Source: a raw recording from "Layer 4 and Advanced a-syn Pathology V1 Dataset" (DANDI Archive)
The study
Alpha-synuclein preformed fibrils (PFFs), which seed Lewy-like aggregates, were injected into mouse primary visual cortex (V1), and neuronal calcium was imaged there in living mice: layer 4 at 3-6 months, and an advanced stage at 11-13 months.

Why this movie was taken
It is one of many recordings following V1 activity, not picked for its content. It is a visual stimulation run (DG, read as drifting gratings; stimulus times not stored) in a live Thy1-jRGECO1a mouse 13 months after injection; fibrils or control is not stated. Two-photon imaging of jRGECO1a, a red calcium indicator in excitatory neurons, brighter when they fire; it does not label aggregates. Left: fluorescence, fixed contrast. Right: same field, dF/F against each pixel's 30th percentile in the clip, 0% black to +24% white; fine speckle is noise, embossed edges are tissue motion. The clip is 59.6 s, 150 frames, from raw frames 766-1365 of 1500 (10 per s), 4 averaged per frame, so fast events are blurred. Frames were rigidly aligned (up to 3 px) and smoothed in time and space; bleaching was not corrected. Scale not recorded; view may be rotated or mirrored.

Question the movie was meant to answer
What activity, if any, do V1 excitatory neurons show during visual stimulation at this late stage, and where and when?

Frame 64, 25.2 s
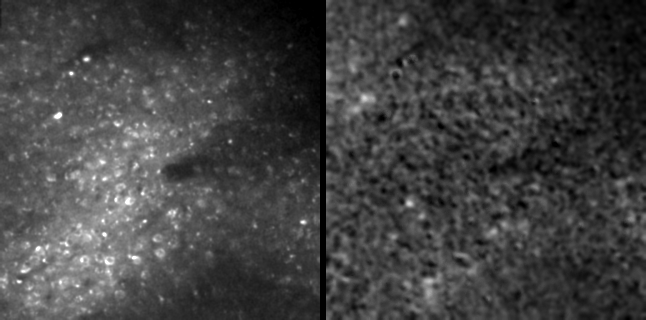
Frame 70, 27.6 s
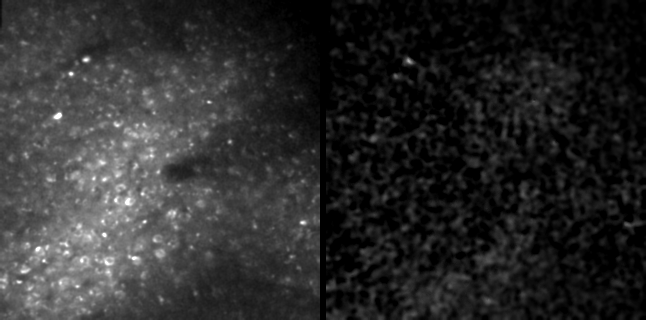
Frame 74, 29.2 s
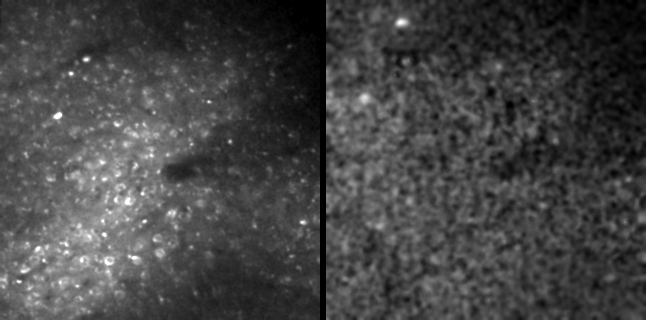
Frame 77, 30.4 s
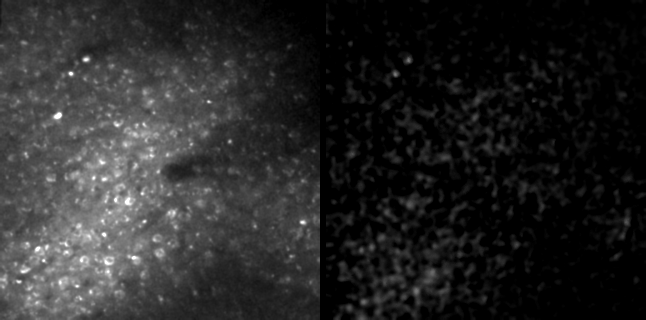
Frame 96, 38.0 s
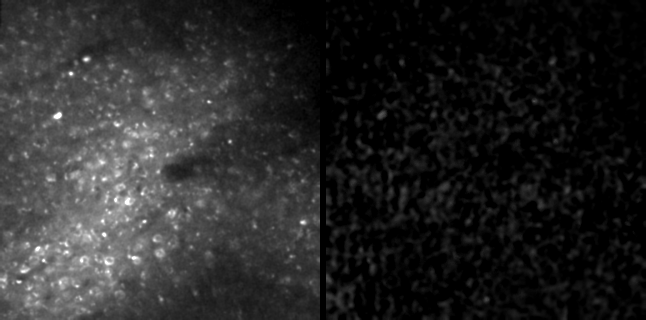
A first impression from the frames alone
A brief group burst occurs as neuropil only starts to recover. At 32.0 s three strong somata, a fourth cell and weaker spots are bright together, without dark partners, and all but the weaker spots are lost by 32.8 s. This is the clearest multi-cell event in the clip, yet neuropil is only moderately raised. So somatic synchrony and the bulk neuropil signal do not simply scale. Established work in fibril-seeded somatosensory cortex reports raised synchrony, as cited in the summary, but an orientation-selective group answering its preferred grating would look the same.

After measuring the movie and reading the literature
Four visual cortex neurons flash together once
In one mouse from a Parkinson's-protein study, four visual cortex neurons brightened within about a second of each other, once in a minute, during a field-wide brightening that recurs about every 4 seconds; a shared response to the moving stripes is likely but could not be tested.

What cannot be tested comes first. There is no stimulus log, behaviour or injection status, and the decisive test, a repeat of this group with one grating, found none. The cause is therefore open.

What is seen is solid but small: 4 somata, 1 event, 1 mouse. At 31.6-32.0 s three somata in the densely labelled band and one across the field brighten by 14-21%, while tissue around them rises 3-5%. With neuropil removed all four exceed z 6 in both frames and are back down by 32.8 s. The image hardly moves and there are no dark partners. Averaging and smoothing could not produce four separate soma signals, but could merge firing up to about a second apart. Neither weaker band spot measured survives neuropil subtraction.

The event is not clearly beyond chance. Four coincident detected sites arise in 7% of free and 13% of phase-kept shuffles. Among 271 unbiased somata a strict threshold finds 3 cells, p about 0.04; looser, noise-limited thresholds rank frame 108 above it.

The field brightens about every 4 s, beyond a noise model in this movie (p 0.0035), and in proportion to local brightness, so it is not stray screen light. I infer that this is the grating cycle. Support elsewhere is uneven: p 0.037, 0.05, 0.055, 0.12 and 0.60 in the other five movies. The burst rides one upstroke, frame 81 being its top, so 'neuropil only starts to recover' is half right. Soma counts and neuropil correlate modestly (r 0.42, noisy threshold), against the claim that they do not scale.

Several measurements oppose stimulus timing: 0 of 4 cells is 4 s locked outside the burst, and event clustering weakens to p 0.073 without the burst cells. In the same field two months earlier the four are identifiable but not co-active (mean pair r -0.035, p 0.73); only two coincide, at chance level. One cell had no event there, so a fixed group is disfavoured, not excluded.

I still favour a stimulus-timed response of a few cells, at about 55%, with chance overlap and a spontaneous or arousal event at about 20% each. A fibril effect is about 4%.

No source paper was found and the record reports no analysis. Healthy V1 has co-active ensembles, some in only one session, and healthy Thy1-jRGECO1a mice show tuned subsets. In fibril-seeded somatosensory cortex, raised correlation was tied to whisking and measured against controls. Nothing is left as new beyond this single example.

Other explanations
1. Chance overlap of independently timed cells: about 20%. For: four-site coincidence p 0.075 in free and 0.13 in phase-kept shuffles. Against: three strong cells of 271 somata, strict threshold, p 0.039 and 0.035. A test on just these four gives p<0.001, but they were chosen because they fired together, so it is circular and not used as evidence.
2. Arousal, running or a spontaneous ensemble in otherwise ordinary cortex: about 20%. For: 1 event, no recurrence in this clip or at 11 months. Against: no extra field-wide surge at that cycle. Behaviour not recorded; untested.
3. Fibril-induced pathological synchrony: about 4%. For: raised correlation in fibril-seeded somatosensory cortex. Against: 1 event of 4 cells. Injection status unknown and no identified control; untested.
4. Motion, focus, averaging or display artefact: about 1%. Against: a check shifts, a check dark-partner test. Rigid in-plane checks do not measure axial shift, but four isolated soma rises beside flat neighbours do not fit one.
Sub-claim that soma activity and neuropil do not scale: not supported; active-soma count and neuropil correlate at r 0.42 (0.43 without the burst), at the noise-limited threshold.

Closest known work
Nearest: PMC8376248 (passages opened): healthy mouse V1, co-active ensembles during gratings exceed shuffles; some persist for weeks, others appear in one session only. Same: a co-active group in V1 under gratings. Different: 50 repeats and formal ensemble detection, against 1 event here.
PMC6181368 (passages opened): healthy Thy1-jRGECO1a mice, V1, gratings in 8 directions; subsets of cells give tuned responses. Same indicator, promoter, area and stimulus type. Different: anaesthetised, logged stimuli, 29 Hz, no group analysis.
PMC8643497 (passages opened): fibril-seeded mice, somatosensory cortex, awake two-photon imaging 9 months after striatal injection. Increased pairwise correlation only with whisking, not when stationary, against controls. Different area, injection site, indicator and measure.
PMC11785254 (passages opened): raised spike-spike coherence at 5-20 Hz in mouse sensorimotor cortex 3 months after fibrils. Electrophysiology, at a timescale this movie cannot resolve.
Left as new: nothing beyond one unreplicated four-cell example in this mouse.

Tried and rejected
- Motion: rejected by shift tracking and dark-partner test.
- Neuropil bleed-through: rejected for A, B, C, E by annulus regression; D and G do not survive.
- Monitor light leak as source of the 4 s rhythm: rejected in the main movie, amplitude proportional to brightness.
- Direction order from trial similarity: no repeat lag found in any movie.
- Group recurrence at 11 months: cells matched at local image r 0.96-0.98, not co-active; at most C and E together.
- Lower thresholds: noise-limited, and they rank frame 108 above the burst.
- Coincidences of 20-24 in rec_16238445: tissue shift. Counts up to 21 in rec_16238431 sit on a large initial decline, so no group size is claimed there.
- Four-cell shuffle p<0.001: circular selection, not used.

